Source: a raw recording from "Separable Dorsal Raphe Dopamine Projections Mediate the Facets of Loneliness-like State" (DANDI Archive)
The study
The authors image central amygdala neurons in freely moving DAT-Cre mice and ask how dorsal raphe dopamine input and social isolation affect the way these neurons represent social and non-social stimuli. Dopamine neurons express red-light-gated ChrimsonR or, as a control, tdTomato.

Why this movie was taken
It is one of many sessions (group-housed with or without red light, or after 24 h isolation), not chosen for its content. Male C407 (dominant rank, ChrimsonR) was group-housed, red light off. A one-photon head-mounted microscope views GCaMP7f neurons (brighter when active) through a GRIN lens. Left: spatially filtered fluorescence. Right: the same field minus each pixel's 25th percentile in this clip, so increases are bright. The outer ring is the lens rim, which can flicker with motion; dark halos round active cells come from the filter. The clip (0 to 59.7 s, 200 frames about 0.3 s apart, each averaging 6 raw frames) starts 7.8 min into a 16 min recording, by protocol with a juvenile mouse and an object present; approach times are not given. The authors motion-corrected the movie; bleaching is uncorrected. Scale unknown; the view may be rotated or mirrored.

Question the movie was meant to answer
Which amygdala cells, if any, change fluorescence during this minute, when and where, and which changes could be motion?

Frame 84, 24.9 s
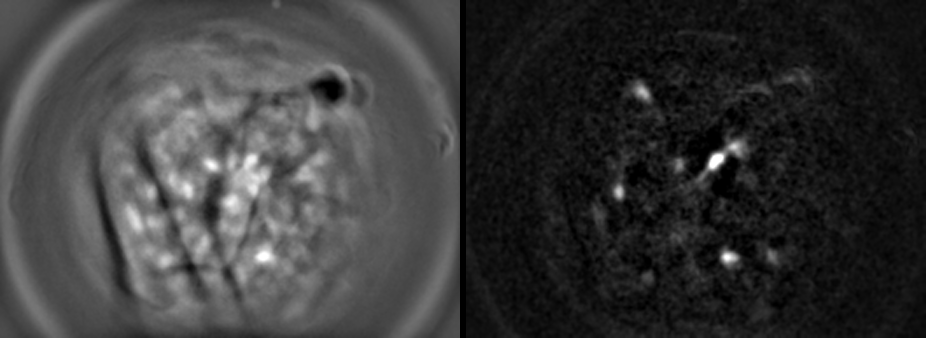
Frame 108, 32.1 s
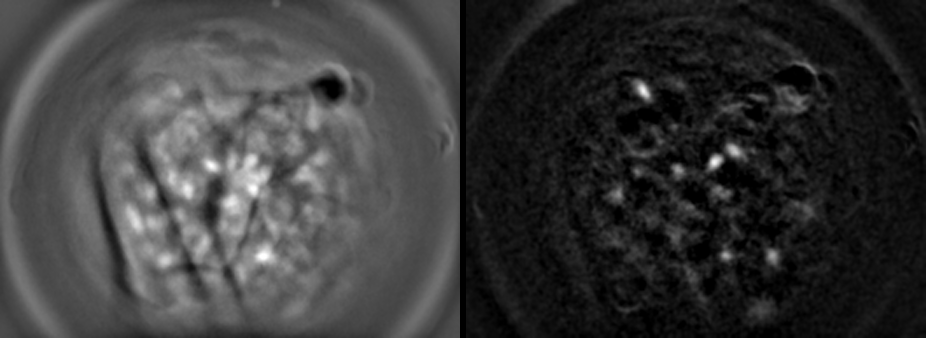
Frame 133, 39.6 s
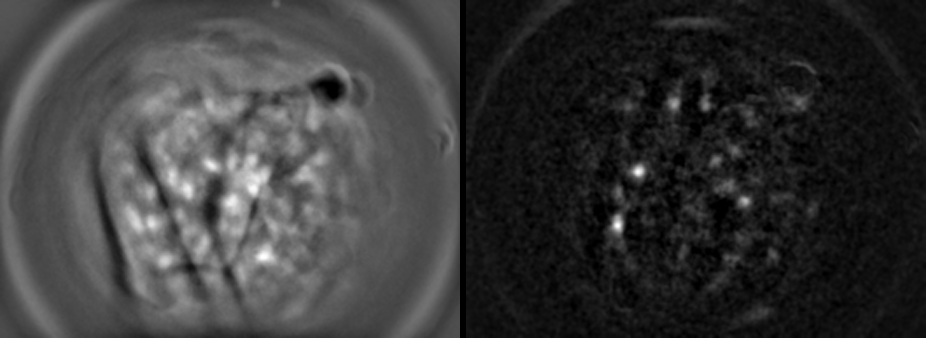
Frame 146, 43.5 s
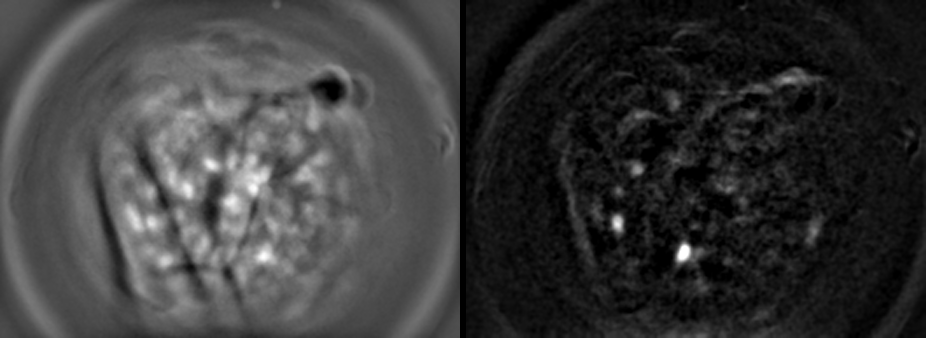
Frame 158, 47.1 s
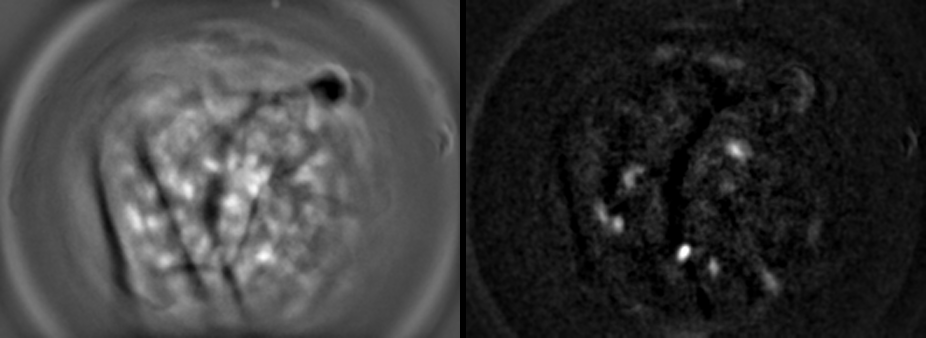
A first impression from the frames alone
Repeated handoff between adjacent cells: one fades as its close neighbour rises. Seen: the central soma dims from 24.9 to 28.8 s as its partner strengthens. The lower cell declines as its neighbour peaks near 27 s. The persistent far-side soma dims near 46 to 47 s as an adjacent spot brightens. The convergence soma weakens as its partner comes to rival it by 51.9 s. Inference: local GABAergic competition could produce such alternation, since central amygdala neurons are mostly inhibitory and connected locally. A technical alternative is serious: the spatial filter puts a dark halo round each active cell, so a dimming cell could unmask a neighbour. The notes treat opposite trends as evidence of independence, but the filter could contribute to them.

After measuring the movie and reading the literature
Nearby amygdala cells take turns no more than chance
In four pairs of nearby amygdala cells one fades while the other brightens, but over five mice such turn-taking between neighbours is about as common as chance and a faint dark surround round each bright cell would give, so there is no evidence that one cell switches the other off.

Not testable here: cause. There are no unfiltered frames, no CNMF-E traces, no behaviour times and only one minute per mouse.

Central amygdala neurons in this movie fire long calcium events: they brighten over seconds and then fade with a median half-decay of 4.8 s. The first reader named four pairs in which one cell fades as a neighbour rises, and suggested local inhibition. I re-measured all eight cells from the left panel after checking motion, at most 0.4 pixel.

The brief opposite trends are there in 4 of 4 pairs, but sustained alternation in none. The central soma and partner rise together and then fade in parallel. The lower cell barely changes while its neighbour rises. The far-side soma had been fading for about 5 s when flagged. The convergence soma drops before its partner's main rise. Over the clip all four pairs correlate positively; within the flagged window two are slightly negative, about -0.1. One fact favours the reader: in 3 of 4 pairs the neighbour starts to rise 0-1.2 s after the soma's peak.

If that were coupling, close pairs should do it more than chance. Pooled over five movies, a neighbour's onset followed a cell's peak within 1.5 s in 16 of 426 ordered close pairs against 12.8 expected, and in 12 against 12.0 after correcting for the dark surround. A two-sided version of the test is borderline (about 32 against 25, p about 0.05), but not in this movie. In the main movie handoff-like close pairs number 15 against 18 expected, and decays steepen no more at near onsets than at distant ones.

Close pairs did spend slightly more time moving oppositely (p=0.009). Inverting the measured surround, about -5% at neighbour distance, removed this (p=0.78), also with a surround taken only from other mice (p=0.82). The control worked: an injected 5% suppression survived correction. The surround's origin is open. The stated filter, simulated, gives only about -1%, and the ring is consistent in this movie but not in all. The correction may therefore be too strong, and some of the surround could be biological.

Inhibition between central amygdala cells is established in slices. Weak or one-way effects could be missed: the onset test missed a 20% cut. The nearest published result is distance-independent correlation in striatum. I found no neighbour-pair analysis in the passages of the source paper I read. My conclusion, about 85%: independent events with slow decay, which overlap by chance.

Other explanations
1. Local GABAergic competition: about 7% as the cause of these four fades. For: lateral central amygdala pairs connect at about 29% and one cell can halt its target (PMC5364643); 3 of 4 onsets fall close to the soma's peak; the surround could be partly biological. Against: central pair rises together, lower cell does not fall during its neighbour's rise, no near-specific steepening, no excess of onsets just after peaks. Sensitivity: injected subtractive suppression of 5% was detected after correction (p<0.001); the onset test caught a 30% cut (p=0.04) but missed 20% and 10% (p=0.15, 0.45). Weak or rare one-way inhibition is untested.

2. Surround/filter alone: may account for the small pooled excess, not the large fades; correction leaves pair traces nearly unchanged, and 5% of a 25-unit neighbour is about 1.3 units against falls of 15-25.

3. Motion or focus: unlikely; shifts at 44-49 s <=0.14 px and other cells do not step at 45.9-47.1 s. But a spot in the dark vessel beside the convergence soma falls about 5 units then, so part of that drop could be vascular.

4. One cell split in two: unlikely; centres 20-43 px apart, different time courses.

5. Shared input recruiting neighbours with a lag: plausible for 1 of 4 pairs (central); untested.

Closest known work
Nearest: PMC11057506 (opened): microendoscopic imaging of sparsely labelled striatal neurons finds low, distance-independent pair correlations and discusses contamination of nearby somata. Same outcome; differs in region and labelling. What is left as new here is only a small null result for central amygdala, one minute per mouse.
- PMC5364643 (opened): slice paired recordings, local inhibition at about 29%; no imaging, millisecond kinetics.
- PMC8260764 (opened): states reciprocal inhibition between central amygdala ON and OFF populations; not neighbour handoffs.
- PMC13735391 (opened): basolateral amygdala, nearby cells MORE synchronised; other region, mainly anaesthetised.
- PMC5871355 (opened): CNMF-E paper; negative dips tied to nearby activity in PCA/ICA traces, a related artefact with a different cause.

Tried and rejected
Could not be run: CNMF-E on unfiltered frames, the full session, behaviour alignment, any causal test. The authors' filter precedes the file, and averaging 6 frames (0.3 s) hides synaptic-speed effects. The 25th-percentile subtraction and clipping of the right panel was avoided by measuring on the left panel. Excerpting to 60 s leaves one event per cell in most cases.

Results against my reading, all kept: uncorrected near/far opposite trend p=0.035 and p=0.009; borderline symmetric onset-peak timing p about 0.05, with single-movie p=0.037-0.048 in other2 and other3 for some settings; surround not reproduced by the simulated filter and inconsistent between movies. Exponential extrapolation: residuals after the neighbour's onset -0.9 to -1.2 units (central, far-side) against -0.2 to -0.6 in a control stretch; the convergence fit failed. Late log-decay is steeper in the central and far-side somata (0.196, 0.197 /s against 0.08-0.11 earlier), unreliable near baseline.

Null: correlation by distance in the pooled set (one movie, other2, was negative at 13-30 px, -0.11+-0.05, n=10) and lags to 8 s.

